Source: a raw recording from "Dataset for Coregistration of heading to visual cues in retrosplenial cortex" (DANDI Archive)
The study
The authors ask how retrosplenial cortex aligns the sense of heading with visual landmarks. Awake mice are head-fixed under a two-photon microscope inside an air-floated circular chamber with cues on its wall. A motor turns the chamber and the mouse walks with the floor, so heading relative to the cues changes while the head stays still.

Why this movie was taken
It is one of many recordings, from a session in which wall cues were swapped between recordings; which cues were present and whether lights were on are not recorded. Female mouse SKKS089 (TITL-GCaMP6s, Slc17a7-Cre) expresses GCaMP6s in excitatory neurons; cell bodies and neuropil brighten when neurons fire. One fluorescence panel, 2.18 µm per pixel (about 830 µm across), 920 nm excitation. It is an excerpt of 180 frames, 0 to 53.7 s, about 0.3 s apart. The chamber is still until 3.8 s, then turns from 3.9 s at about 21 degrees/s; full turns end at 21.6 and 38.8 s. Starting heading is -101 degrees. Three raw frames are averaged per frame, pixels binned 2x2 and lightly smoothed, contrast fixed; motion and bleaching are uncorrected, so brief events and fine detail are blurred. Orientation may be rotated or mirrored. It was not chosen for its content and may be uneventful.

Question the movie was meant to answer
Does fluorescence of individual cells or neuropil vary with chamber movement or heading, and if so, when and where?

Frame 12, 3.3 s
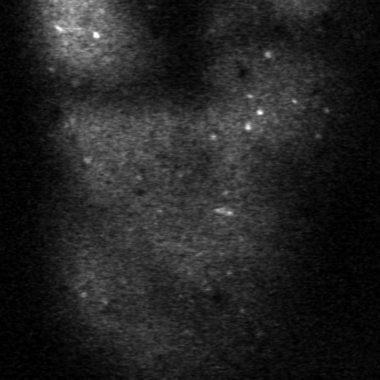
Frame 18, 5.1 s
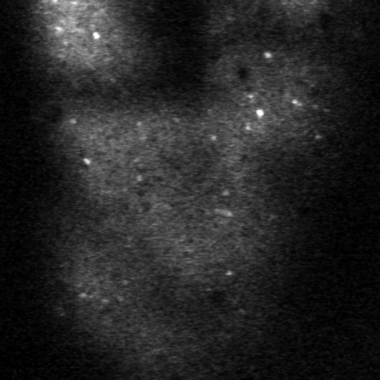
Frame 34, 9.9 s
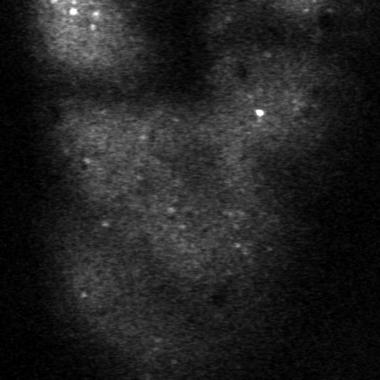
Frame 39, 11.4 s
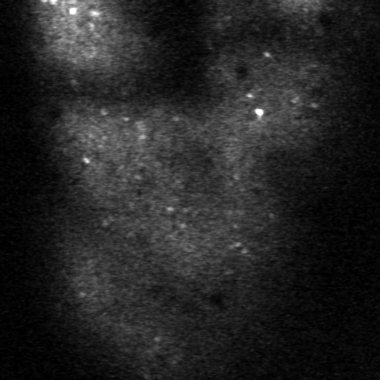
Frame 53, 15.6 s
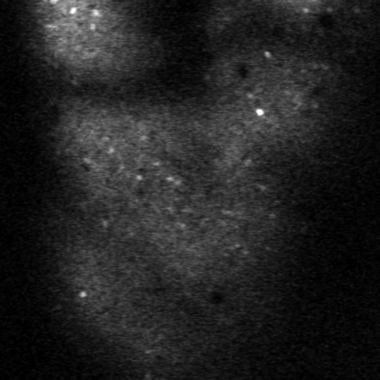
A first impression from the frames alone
The opening set of active cells is largely rebuilt 30 to 45 s later, after a middle period carried by other cells. Seen: at 1.5 to 6 s at least six sites are lit: the patch's leading cell, its thin streak, the elongated central structure, the partner later seen in the marginal pair, a cell next to the strongest cell's cluster, and an outer cluster satellite. Most are dark from about 8 to 29 s, while other cells dominate. They then return one by one at the same positions: central structure from about 29 s, patch streak from about 30 s, patch leader and marginal partner by 36.6 s, satellite by about 45 s, and the cell beside the cluster by 48.9 s. The notes say similarity falls within 10 s and does not recover one turn later, but do not describe this return at a longer lag. Inference: retrosplenial cortex may revisit an earlier ensemble under a slow internal variable such as arousal, posture or walking style, rather than heading. The return lasts through more than 180 degrees, so heading alone does not explain it. The main rival is a focal plane that left and slowly came back. Staggered returns exclude a single depth jump but not gradual drift.

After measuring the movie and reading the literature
Early cells re-light later, beyond chance uncertain
In one mouse cortex movie 8 of 21 to 11 of 17 cells lit in the first seconds, depending on how cells are listed, go dim and light up again about half a minute later at staggered times, but whether this exceeds what a busier late period would give depends on the test.

Two needed tests cannot be run: pupil or gait, and a z-stack. Of those that could be run, the ones that allow for a busier late period did not reach significance, so a revisited ensemble is not established.

What is seen: cells lit in the first 6 s fade, and some re-light at the same positions from about 29 to 48 s. All six sites named by the reader behave this way. Two equally bright early sites do not: the spot at (248,127) and the left half of the elongated structure.

How many return depends on how cells are listed. With sites found by their activity, 8 of 21 return. With somata found in dim frames, 11 of 17 return, and from mid-movie frames only, 7 of 11; only 1 early cell in each list is on mid-movie. My first submission relied on the activity-found list, which is biased against return because any comparison cell must be active somewhere. The new lists favour the reader: return exceeds circular-shift surrogates (0.65 against 0.41, p=0.010; 0.64 against 0.40, p=0.007). But surrogates spread activity evenly, and the real late epoch has 40-60 sites on against 15-20 earlier. Among active cells, 11 of 15 early cells against 37 of 73 others are on late, p=0.09; in the second list p=0.17. The whole-population pattern correlation between early and late is 0.07, p=0.16, and the z-scored one equals its surrogate. Returners are not mutually coherent late on.

None of 5 other movies exceeds surrogates in the soma test. One, rec_16005531, does show an early-late resemblance by pattern correlation (p=0.015).

Focus change is unlikely: quiet-tissue texture early resembles the middle as much as the late period, though its sensitivity to depth is uncalibrated. Heading alone does not explain it: all six sites are off when early headings recur one turn later, though four are on at the third pass.

Could processing make it? Averaging three frames and binning cannot create a 25 s gap, and the lateral motion is small. A single-plane excerpt can: depth changes are invisible, neighbouring cells can merge, and 54 s holds one cycle, so slow independent activity can look like return.

The nearest paper opened is Okun et al.: slow, arousal-linked, opposed groups in prefrontal cortex. The source passages read do not report this. What remains is a suggestive partial return in one movie, cause untested.

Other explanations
1. Shared slow state (arousal, gait, posture) with an early-like state recurring: about 25%. For: 11 of 17 return while 1 of 17 is on mid-movie; infraslow arousal coupling with opposite-sign groups is known. Against: staggered, incoherent returners; single cycle. Required test, pupil or gait, cannot be run.

2. Focal plane left and returned: about 8%. Against: in quiet tissue, texture correlates 0.93-0.94 early-mid, 0.93-0.95 early-late, 0.93-0.97 mid-late; vessel and texture contrast show no clear trend, and strongest-cell width scatters (1.60-1.97 px) without order. For: no z-stack, and no known depth step to calibrate how sensitive texture is.

3. Heading tuning: about 5%. Against: early headings recur at 18.5-24.5 s with all six named sites off; median turn-to-turn tuning r -0.09 against 0.00 +/- 0.03 over one pair of turns. For: on the third pass (36-42 s) four of six sites are on for half or more of the frames, and early resemblance to 35-41 s beat a wrap-around null (p=0.002 here; p=0.000-0.002 in three other movies). With no wrap-around it does not (p=0.14 here; 0.09-0.67 in those three).

4. Lateral motion, bleaching, saturation: about 2%.

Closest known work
PMC6458908 (opened, passages), nearest: Okun et al. 2019, mouse prefrontal spikes. Rates vary over tens of seconds, largely determined by arousal, with some neurons anticorrelated with the population. Same: slow waxing and waning and opposed groups. Differs: prefrontal, electrophysiology, pupil measured. Left as new: only that a similar slow turnover with partial return is seen in one retrosplenial movie during imposed rotation.

PMC8376248 (opened, passages): Perez-Ortega et al. 2021, V1 two-photon ensembles that recur beyond shuffles. Same: reappearing sets, circular-shift logic. Differs: V1, sessions minutes to weeks apart, many repeats.

PMC10082791 (opened, passages): source paper, same preparation, heading tuning only.

PMC11136495 (abstract opening only, not opened): cortex sampling activation motifs with behaviour and state.

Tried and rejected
Circular-shift correlation matrix: wraps the movie's ends together, so its expected value depends on position; replaced by identity permutation with a correction over windows. Early-on against not-early mid-dark cells (8 of 21 against 39%, p=0.65), permutation and brightness matching: all use activity-detected sites, hence biased against return; soma lists from dim or mid-movie frames added. Those lists are small, and Fisher tests over all listed spots (p about 1e-7) were not used as proof, since silent spots inflate them; other movies give similar odds ratios between distant windows. Injected return of 25% of early cells for the whole late epoch was detected. Top-12 early cells return 8 times, against 2-4 for windows starting 9-22.5 s and 7 for the one starting at 27 s. Transfer to rec_16005545: vessels match, local offsets scatter by about 3 px, sites weak.

